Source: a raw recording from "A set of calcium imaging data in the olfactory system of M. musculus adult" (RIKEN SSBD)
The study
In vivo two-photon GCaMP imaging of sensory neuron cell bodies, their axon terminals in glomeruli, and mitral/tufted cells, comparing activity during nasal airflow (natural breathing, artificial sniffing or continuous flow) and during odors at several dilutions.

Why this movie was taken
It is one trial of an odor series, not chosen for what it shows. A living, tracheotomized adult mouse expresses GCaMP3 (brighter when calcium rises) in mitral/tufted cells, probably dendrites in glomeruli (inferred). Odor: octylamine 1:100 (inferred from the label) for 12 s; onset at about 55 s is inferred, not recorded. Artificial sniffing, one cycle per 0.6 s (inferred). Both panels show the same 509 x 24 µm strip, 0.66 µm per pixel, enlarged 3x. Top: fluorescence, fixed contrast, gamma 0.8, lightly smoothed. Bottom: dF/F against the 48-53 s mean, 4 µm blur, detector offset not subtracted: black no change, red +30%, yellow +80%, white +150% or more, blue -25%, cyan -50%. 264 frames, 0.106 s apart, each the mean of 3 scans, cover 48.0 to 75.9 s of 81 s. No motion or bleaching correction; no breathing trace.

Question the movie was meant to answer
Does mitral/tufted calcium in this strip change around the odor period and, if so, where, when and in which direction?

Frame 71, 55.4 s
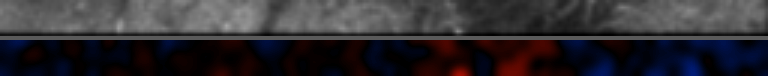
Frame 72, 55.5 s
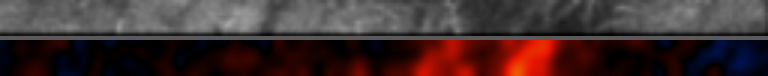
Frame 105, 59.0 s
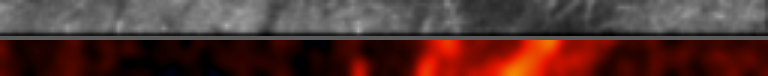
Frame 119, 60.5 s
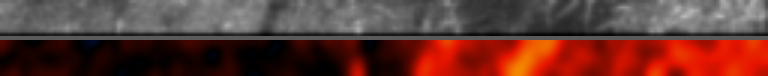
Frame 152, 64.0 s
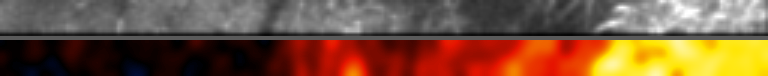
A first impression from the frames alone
Neighbouring regions answer one odor about four seconds apart, and the late one ends strongest. Seen: the gap jumps at 55.4-55.5 s, peaks near +80% and sags. The block beyond it ramps slowly, passes +10% near 59.3 s and reaches +80-90% by 63.5 s. The far end strengthens first and the gap margin last, so activity does not spread outward from the gap. Per the notes, three other octylamine trials repeat the order with a shorter delay (about 2.5-3.5 s against 4.5 s to reach +20%). Known: in other mice glutamate input can adapt in some glomeruli and grow slowly in others. Inference: slow odor build-up in mucus, low receptor sensitivity or early local inhibition could set a latency of many sniffs. Why the latency varies between trials is unexplained.

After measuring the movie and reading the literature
Late odor response slips further between repeat trials
In one strip of one mouse's olfactory bulb, one patch answers the smell octylamine at once and with the same timing in all four trials, while three neighbouring areas start seconds later and, in two of the four trials, later still.

The cause cannot be tested here: there is no odor trace, blank, dilution, drug or sensory-terminal recording. What follows separates what is seen from what is inferred; n is four trials of one odor in one field.

Seen. The dark gap jumps within one or two frames at 55.4-55.5 s and sags to about half. The block beyond it stays within 2% of baseline for about three seconds in file 20, reaches +20% 4.6 s after the gap and peaks at +95%. The margin nearest the gap follows the block, and a middle region on the gap's other side rises later still. This order holds in 4 of 4 trials; delays above 4 s in 1 of 4. Calling the regions separate glomeruli is inference from their borders.

Aligned to the gap, gap traces superimpose in 4 of 4 trials, while the late areas slip in 2 of 3 comparisons with file 16: every one of 19 tiles is later in file 18 (medians 0.65-0.84 s) and in file 20 (1.6-1.95 s). File 17 speaks against a steady trend: block and margin hardly move and the middle comes slightly earlier.

Could processing make this? Each frame averages three scans (0.1 s), the panel blurs over 4 um and my smoothing is one sniff, all far below seconds. Columns between the late regions fall while these rise. The slip persists in the grey panel without dF/F division. The 48-76 s excerpt hides earlier history. Files 18 and 20 are offset by 1.3 and 3.5 um, three times what I first stated, and brighter; row bands and aligned tiles argue against an in-plane cause for the block, but a focus change is untested.

Inferred. I favour, at about 45%, odor strength growing over sniffs with a sensitive gap and less sensitive late regions. Published glutamate imaging gives the kind (PMC8059884; PMC8578712). Against it: block and margin shift rather than stretch, their grey amplitude does not fall, and gap saturation is assumed. The middle region, fitted better by a stretch, disagrees with the block. Early inhibition (25%) rests on a 0-3% dip; a delivery fault (20%) needs a photoionization record to exclude.

The source paper could not be opened. Fast adapting beside slow responses is known. What remains possibly new is the joint slip of late regions beside an early one with fixed timing, in two of three comparisons, which ordinary olfactometer behaviour could explain.

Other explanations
1. Early local inhibition or late disinhibition, about 25%. For: delay with kept slope; small first-sniff block values (-0.9, 0.0, -1.2, -1.7%; far end -2.8% in file 20). Against: only about 0-3 baseline SD; gap drive is the same in 4 of 4 trials while the delay changes. The test, GABA block, cannot be run.
2. Late odor delivery or a change in nasal patency with the gap seeing an early trace, about 20%. For: joint shift with conserved shape and amplitude. Against: the gap shows no second step when the block rises, unless saturated. The test, a photoionization record, does not exist.
3. Recurrent build-up or slow glutamate facilitation within late glomeruli, about 7%. For: such responses are in print. Against: does not alone explain separate regions slipping together.
4. Motion, saturation, bleaching, colour scaling, spill-over or averaging, under 3% for the in-trial delay. A field or focus difference as cause of the between-trial slip: about 5%, since file 20 is offset 3.5 um and all baselines are brighter (silent left +23%, block +30%); in-plane rows and tiles argue against it.
5. Spread from the gap, under 2%: margin nearest the gap is later than the block in 4 of 4.

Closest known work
Nearest: PMC8059884 (passages read; Moran 2021). Glutamate onto mitral/tufted dendrites adapts in some glomeruli and facilitates slowly in others for the same odor; concentration recruits slowly increasing responses in weakly responding glomeruli; calcium follows glutamate (r 0.87-0.90). Same: mixed kinetics. Left as new: a joint 0.7-1.9 s slip of late regions between trials (2 of 3 comparisons) beside an unchanged early one; the passages describe patterns as consistent over repeats.

PMC8578712 (passages read): slow patterns persist with less adaptation after blocking postsynaptic glutamate receptors. No onset slip in those passages.

PMC8474650 (passages read): 18/500 mitral/tufted glomeruli typically rise slowly to the first pulse and are suppressed on repeats. Differs: suppression, not later onset.

PMC6397951 (passages read): glomerulus-specific onsets, but within about 150 ms.

PMC6768483 (passages read): regional rise-time differences; strongest can be slowest; some lateral glomeruli answer only after odor delivery.

PMC9352350 (passages read): equipment washed to limit odorant adsorption; does not test it.

PMC3610170 (opened): nothing matching in the passages returned.

PMC6674558 (Spors 2006): not in the open collection, not compared.

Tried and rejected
Spread from gap: rejected. Clear early suppression: 0 to -3%, not decisive. Aligning trials to gap onset: delay differences remain. One stretch for all late regions: worse for block and margin, slightly better for middle. One pure delay for all: fails for the middle region by the same test. Field offset: first size was wrong by threefold; retested by row and aligned tile, does not account for the block. A steady trend over trials: not supported, file 17 is not jointly later than 16 and file order is only assumed to be recording order. Other unexplained: the edge filaments' first peak is lower in files 17-20 than 16 in the colour panel (0.45-0.48 against 0.51) but flat in grey; the gap in file 17 fits a 1.13-1.14 stretch slightly better; the middle's sniff oscillation is weak in file 20 (0.008).

